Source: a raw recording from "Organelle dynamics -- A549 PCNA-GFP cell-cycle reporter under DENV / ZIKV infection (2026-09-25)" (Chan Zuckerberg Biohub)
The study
Live A549 human lung adenocarcinoma cells, endogenously tagged with PCNA-GFP, were left uninfected or infected with dengue or Zika virus at MOI 5 (70,000 cells seeded per well) and imaged in 3D on a correlative label-free and light-sheet microscope. The collection, 33 fields per condition, records cell-cycle state and cell behaviour during infection.

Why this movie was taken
It is one field of the dengue-infected well, not chosen for what it shows, so it may be uneventful. Left panel: PCNA-GFP (white), a reporter of DNA replication foci in S phase. Right panel: label-free phase of the same field, one plane. 0.227 µm per pixel; 91 frames, 30 min apart, from 3 h to 48 h after infection; virus was added before filming began. No channel reports which cells are infected. Fluorescence is a projection that may not span the cells' whole depth, reduced in size, with fixed contrast and gamma 0.55; the brightest parts can saturate. Bleaching, drift and focus are uncorrected. Fields of one well can overlap, so they are not independent replicates. Uninfected (C2) and Zika (C4) wells were filmed the same way.

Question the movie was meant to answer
How do the PCNA signal, cell-cycle progression and cell appearance behave over time in a dengue-exposed culture?

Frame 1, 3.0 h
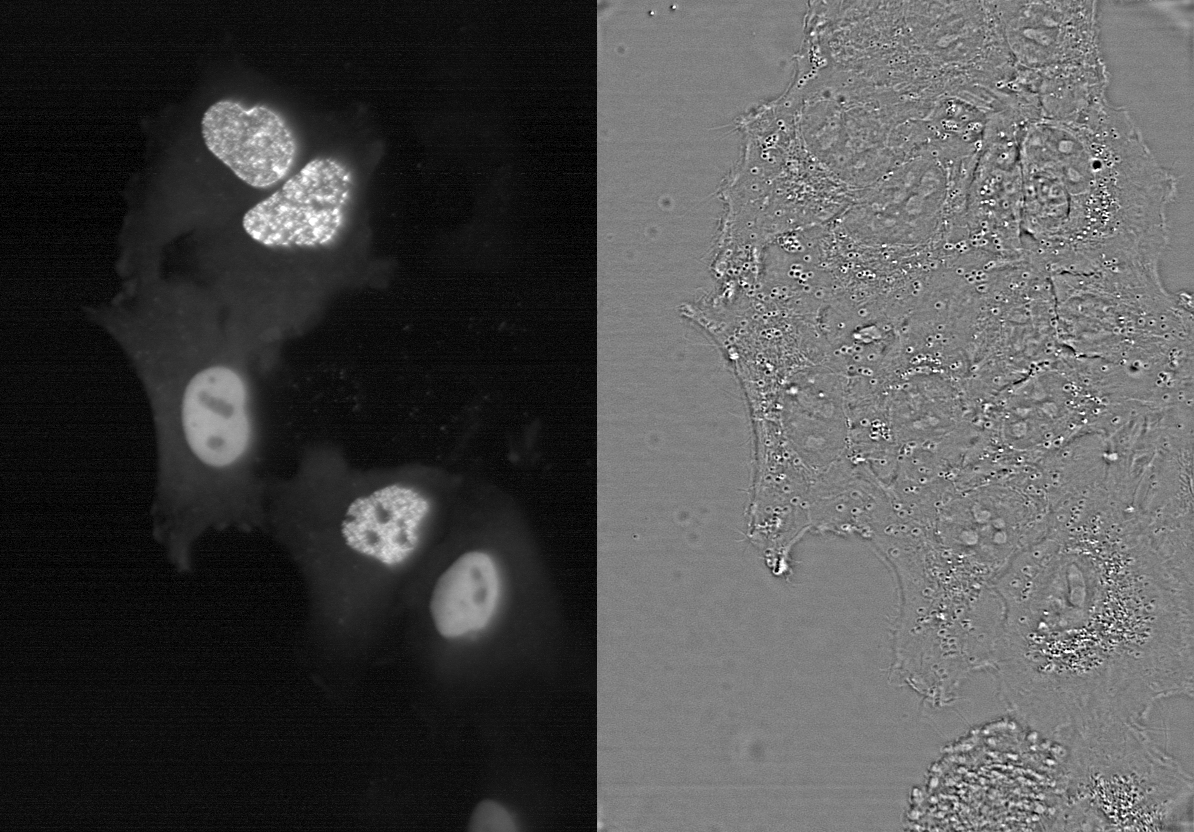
These are A549 lung carcinoma cells in a spread, flat island with an open margin. PCNA is the sliding clamp that tethers DNA polymerases to replicating DNA. It is diffuse in the nucleus in G1 and G2 and gathers into foci in S phase, so PCNA-GFP reads out each cell's replication program. Dengue is an RNA virus known to replicate on ER membranes in the cytoplasm, so any effect on PCNA would be indirect. The movie asks whether exposed cells still complete S phase, divide and survive.

At 3 h the cells are out of step, as expected of an unsynchronised culture. Three nuclei are replicating. One is filled with fine foci that spare its nucleoli, suggesting early S. The neighbouring pair has foci too, coarser in one and with a bright edge in the other, probably mid S or later; they may be sisters or share one cytoplasm. Two other nuclei are smooth with dark nucleoli, so G1 or G2, which only their next step will distinguish. Phase shows several nuclei with no detectable GFP, so the reporter follows only a subset.

Most cells are well spread with droplet-like granules; one densely granular, compact cell at the lower edge may be stressed, but at 3 h, with no infection marker, that cannot be attributed to dengue.

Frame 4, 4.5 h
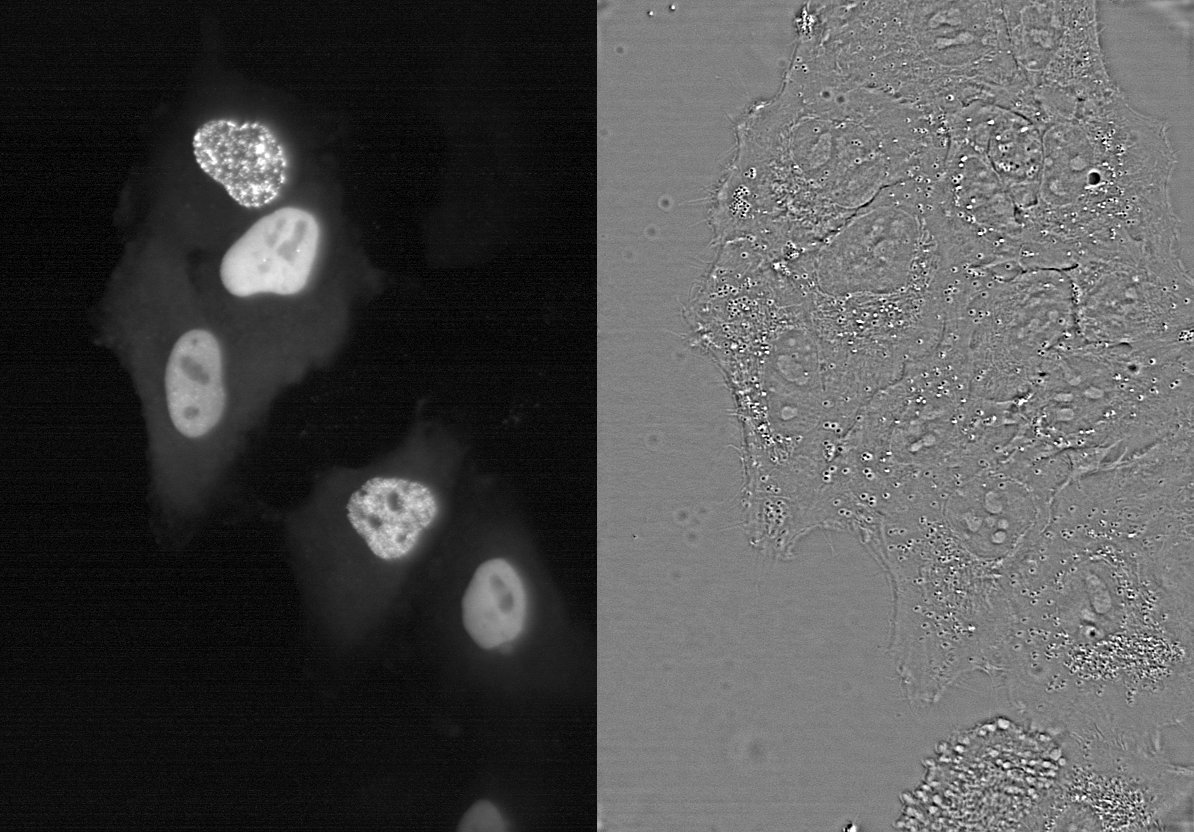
One replicating cell of the upper pair finishes S phase here. Its PCNA is still packed in coarse, bright foci at 3.5 h, but by 4.0 h it is spread through the nucleus with only a few spots left, and fewer still at 4.5 h. The nucleoplasm stays bright, so the clamps were probably unloaded from finished DNA (known to require ATAD5) rather than destroyed. This cell is now probably in G2, and mitosis would be the next test.

Its neighbour runs behind: its foci become sparser and more distinct, as in mid-to-late S. That asynchrony, plus a boundary between them in phase, argues against the shared cytoplasm I suggested. The lower replicating nucleus keeps its fine foci, consistent with a longer stretch of S ahead.

The smooth nucleus at the open margin shows faint grain at 4.5 h, possibly S-phase entry from G1, but one frame cannot settle it. DNA synthesis therefore completes in at least one exposed cell, whose infection status is unknown.

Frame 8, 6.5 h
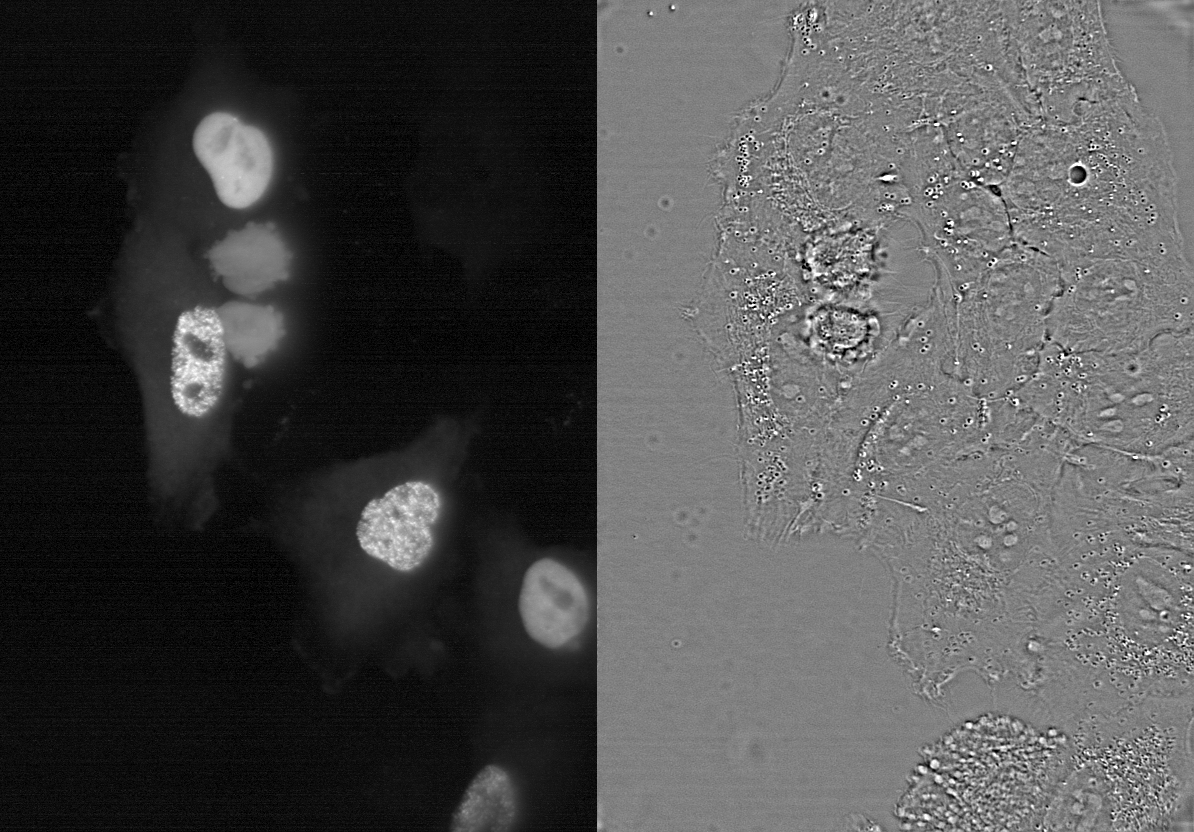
The cell that finished S phase near 4 h passes the mitosis test I set, dividing about two hours later. Its nucleoli fade by 5.5 h, as expected when rRNA synthesis shuts down before mitosis. By 6.0 h it has rounded up and PCNA fills the whole cell, dimmer because nuclear envelope breakdown releases it into a larger volume. A faint darker band across the middle is probably the metaphase plate, which excludes PCNA. By 6.5 h two daughters lie on either side of that plane, their surfaces blebbing as is common in late division while cortical tension is high. Neither shows a distinct PCNA-rich nucleus yet.

Its upper neighbour finishes S phase too: sparse, large foci at 5.5 h, typical of late-replicating heterochromatin, are gone by 6.0 h. The margin nucleus fills with foci from 5.0 h, confirming S-phase entry from G1. The nucleus at the lower edge turns grainy at 6.5 h, perhaps also starting. Replication and division thus still proceed in this dengue-exposed culture, although these cells may be uninfected.

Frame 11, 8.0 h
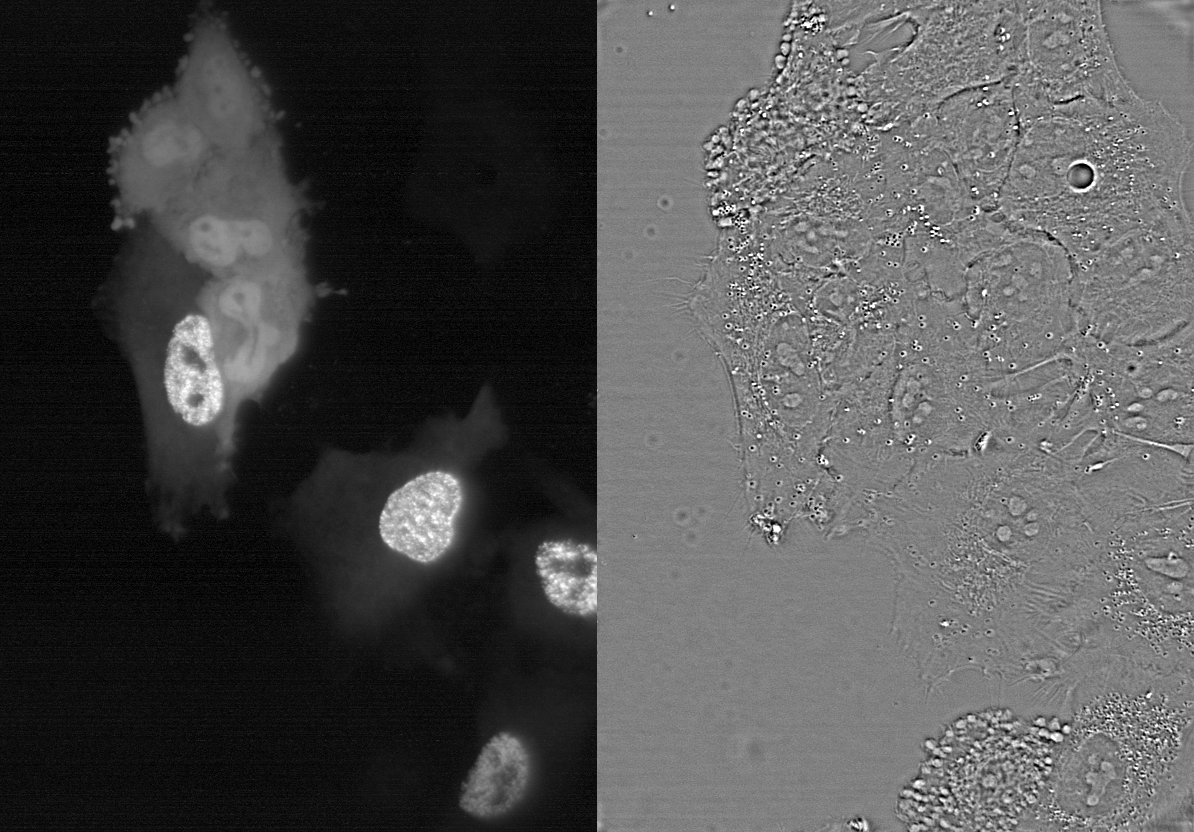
The second of the two upper cells that finished replication now divides as well, so both have gone from S phase through mitosis in this exposed culture. Its PCNA is still nuclear at 7.0 h. By 7.5 h the cell has rounded and released the clamp throughout, and by 8.0 h two blebbing daughters are flattening with faint nuclei. G2 therefore lasted only about 1.5 h, against about 2 h in its neighbour.

The first pair of daughters re-spread by 7.0 h and then slowly regain nuclear PCNA. Much of it remains cytoplasmic, probably because re-formed nuclei are still importing it. These nuclei lack foci, fitting early G1, and are lobed or curved. Incomplete reshaping after mitosis could explain that, as could a segregation error.

The right-edge nucleus, smooth at 6.5 h, turns grainy at 7.0 h and strongly focal by 7.5 h, so it was in G1 and has entered S. The lower-edge nucleus stays grainy, supporting S-phase entry there too.

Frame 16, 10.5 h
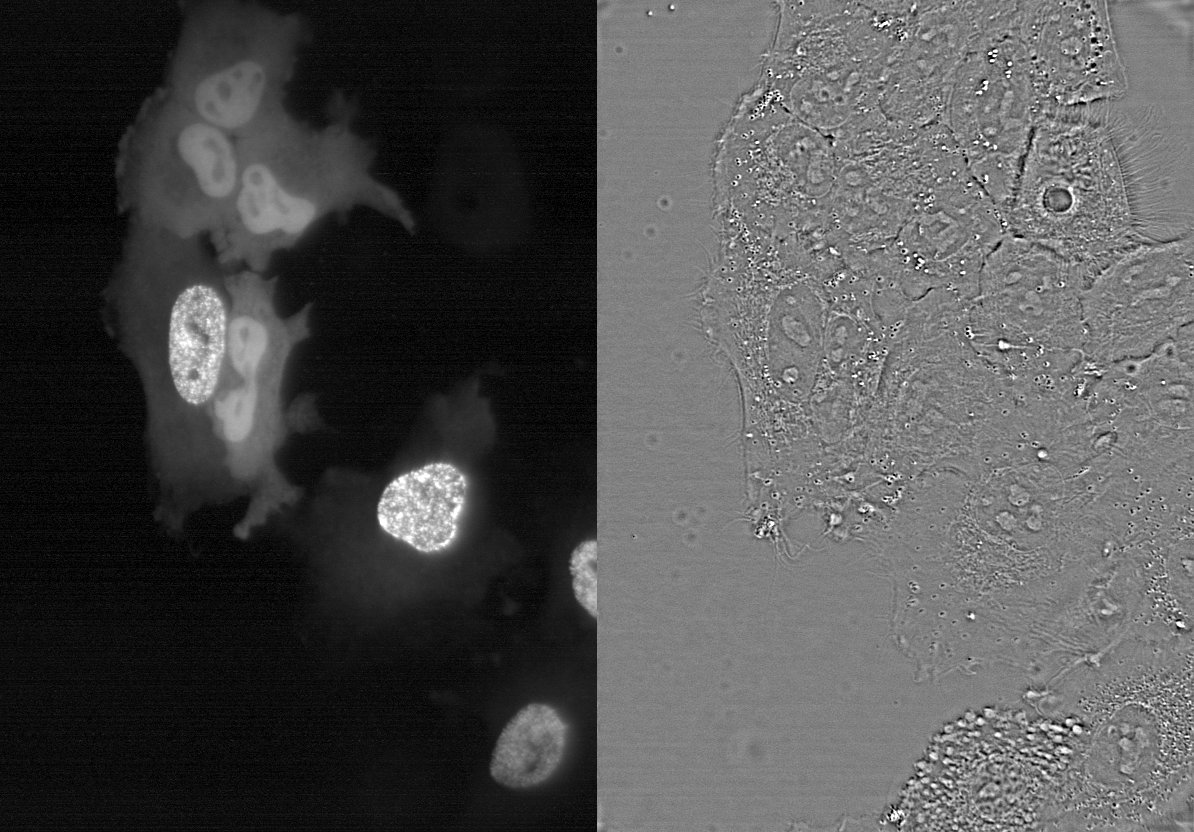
The four new daughters settle into G1. The second pair stops blebbing and flattens by about 9.5 h, and its nuclei become compact ovals with dark nucleoli. All four regain nuclear PCNA without foci, so import and nucleolar reassembly proceed and none has re-entered S phase. The first pair moves apart, the lower sister stretching along the margin cell. Both nuclei stay lobed, the lower one dumbbell-like, four hours after division. Their younger neighbours rounded up faster, so slow reshaping now looks less likely than a segregation error or malformed envelope, though crowding could contribute.

The central nucleus, replicating since at least 3 h, gains brighter foci, some along its rim, by 10–10.5 h, suggesting progress into mid S. The margin nucleus still carries fine foci and seems slightly larger, while the lower-edge nucleus remains finely grained.

At 10.5 h the vacuole-bearing cell at the island's far margin abruptly retracts, leaving retraction fibres. Mitotic rounding or stress could cause this; division would distinguish them.

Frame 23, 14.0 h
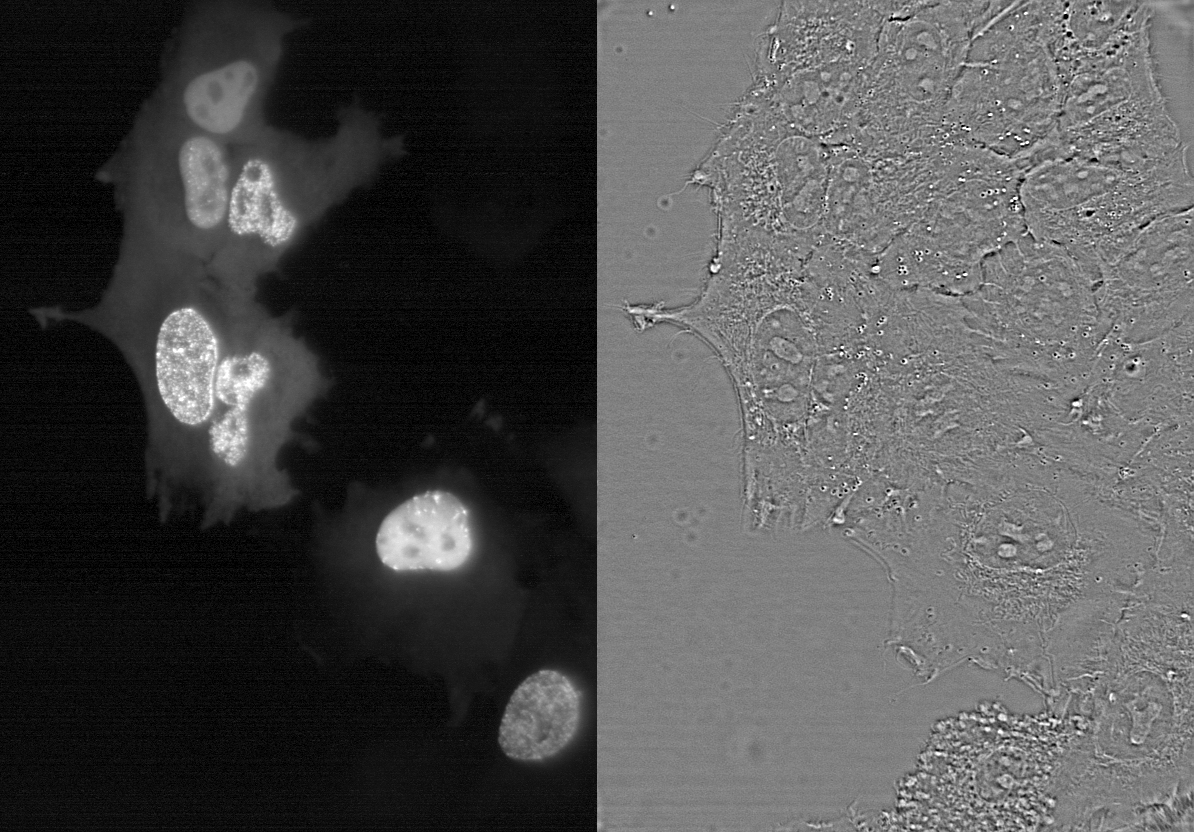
The first pair of daughters, the ones with lobed nuclei, re-enter S phase together. Both are smooth at 12.0 h and packed with PCNA foci by 13.0 h, so G1 took about 6 h. Sisters often share such timing through inherited regulators. If their nuclear shape reflects a segregation error, it has not triggered a lasting G1 arrest, although A549 cells are known to have wild-type p53. In the second pair, one sister becomes grainy at 14.0 h, perhaps starting S, while the other stays smooth.

The central nucleus nears the end of replication. Its foci coarsen until 12.0 h, then by 13.0 h most PCNA is diffuse, leaving a few mainly peripheral spots, probably late-replicating heterochromatin. A few persist at 14.0 h, so its S phase has lasted at least 10 h. The margin nucleus gains a bright rim, suggesting mid S.

The retracting, vacuole-bearing cell was in mitosis: two daughters with faint PCNA separate at 11.0 h and then re-spread. One apparently inherits the vacuole, which shrinks. Stress alone is thus no longer needed to explain its retraction.

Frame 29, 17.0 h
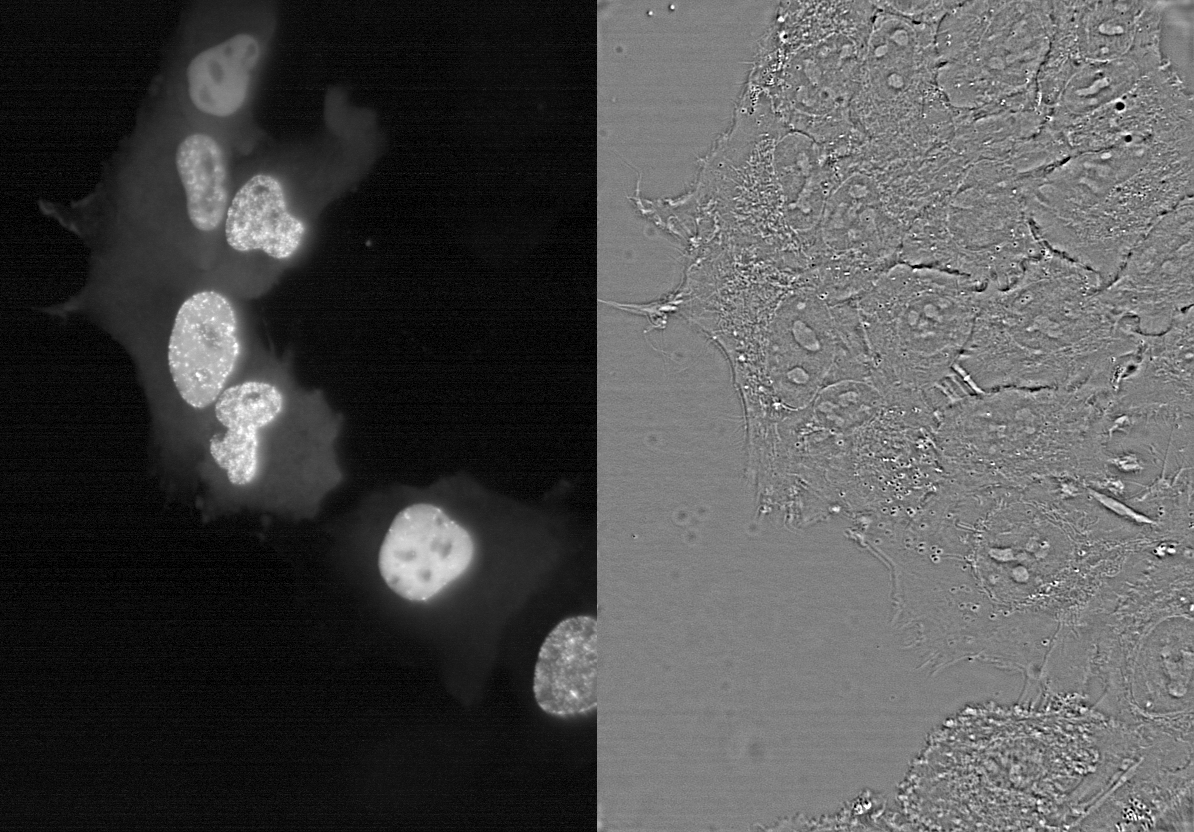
The margin cell's replication pattern changes abruptly, although its S phase is not clearly over. Its PCNA foci grow coarser and more distinct through 16.5 h, then by 17.0 h most of the clamp is diffuse. Many small foci remain across the nucleus, which is still grainier than the post-replicative central one. It entered at 5.0 h, so after about 12 h this may be the end of bulk replication or a lull before the last heterochromatin replicates; only its next step can tell. The central nucleus ends more slowly. Its peripheral spots dwindle over four hours and a few faint ones remain, perhaps slow late heterochromatin or persistent repair sites.

The grainy sister of the second pair now has clear foci, confirming S-phase entry, while the other stays smooth, so this pair has lost synchrony. The lobed sisters keep replicating; the upper nucleus becomes more compact, the lower stays constricted. The lower-right nucleus gains a rim, suggesting mid S.

A cell without detectable GFP rounds up by 15.0 h and is flat by 15.5 h, with new borders there, so it probably divided. The granular lower-edge cell spreads wider, arguing against imminent death.

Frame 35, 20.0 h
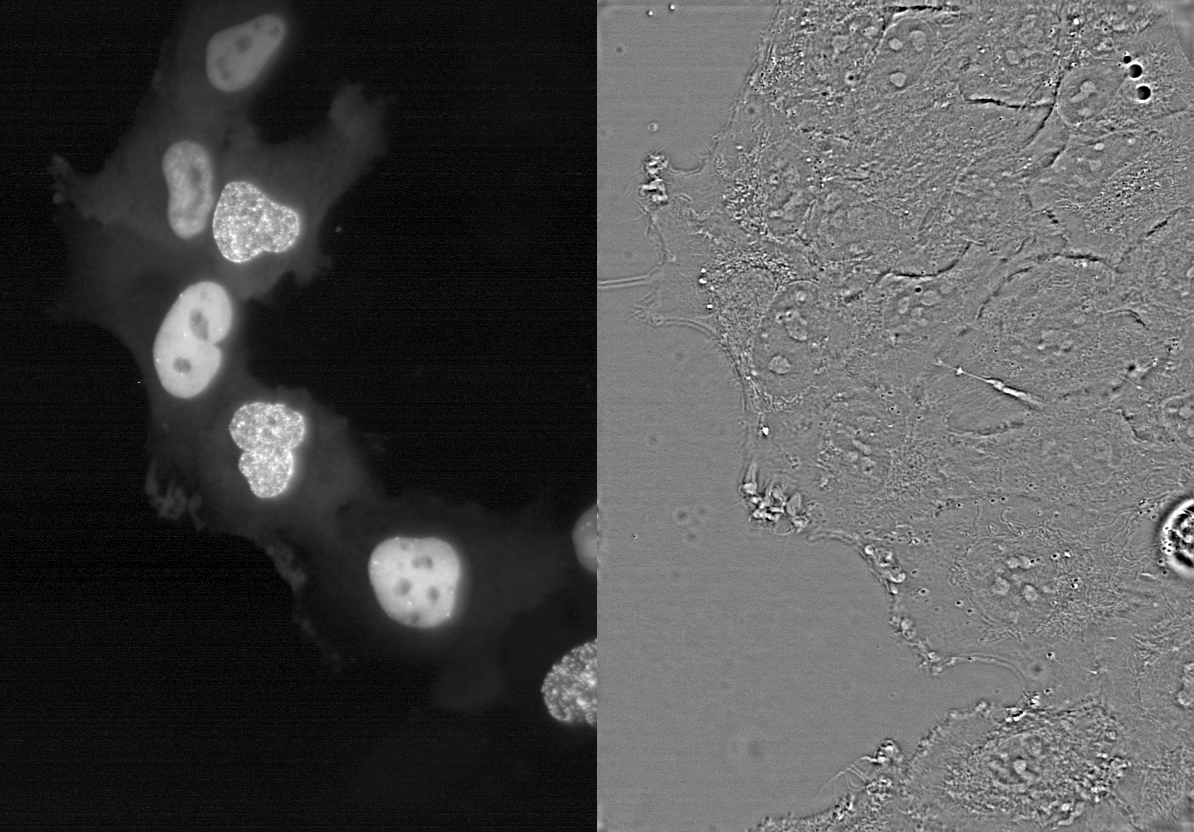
The margin cell finishes S phase now. The diffuse PCNA of 17.0 h was a brief lull, probably between the mid and late programs. From 17.5 h the clamp gathers again, into foci that grow larger, brighter and fewer until 19.5 h, as expected when clustered heterochromatin replicates last. By 20.0 h almost all of it is released and the nucleoli stand out as dark gaps. S phase thus took about 15 h, and this cell is probably entering G2.

The central nucleus went through similar large late foci at 12.0 h before its own release. It keeps diffuse PCNA and a few rim spots seven hours later, without dividing, whereas two earlier cells needed about 2 h. A G2 delay with lingering repair sites is plausible; dengue cannot be blamed without an infection marker.

The lobed sisters and lower-right nucleus are still replicating. At the right edge, a PCNA-GFP cell comes into view at 17.5 h already granular and blebbing, and is then rounded with its PCNA in uneven bright clumps. Mitosis would spread the clamp evenly, so this cell is probably dying. It may be the right-edge cell that left the field in S phase at about 12 h.

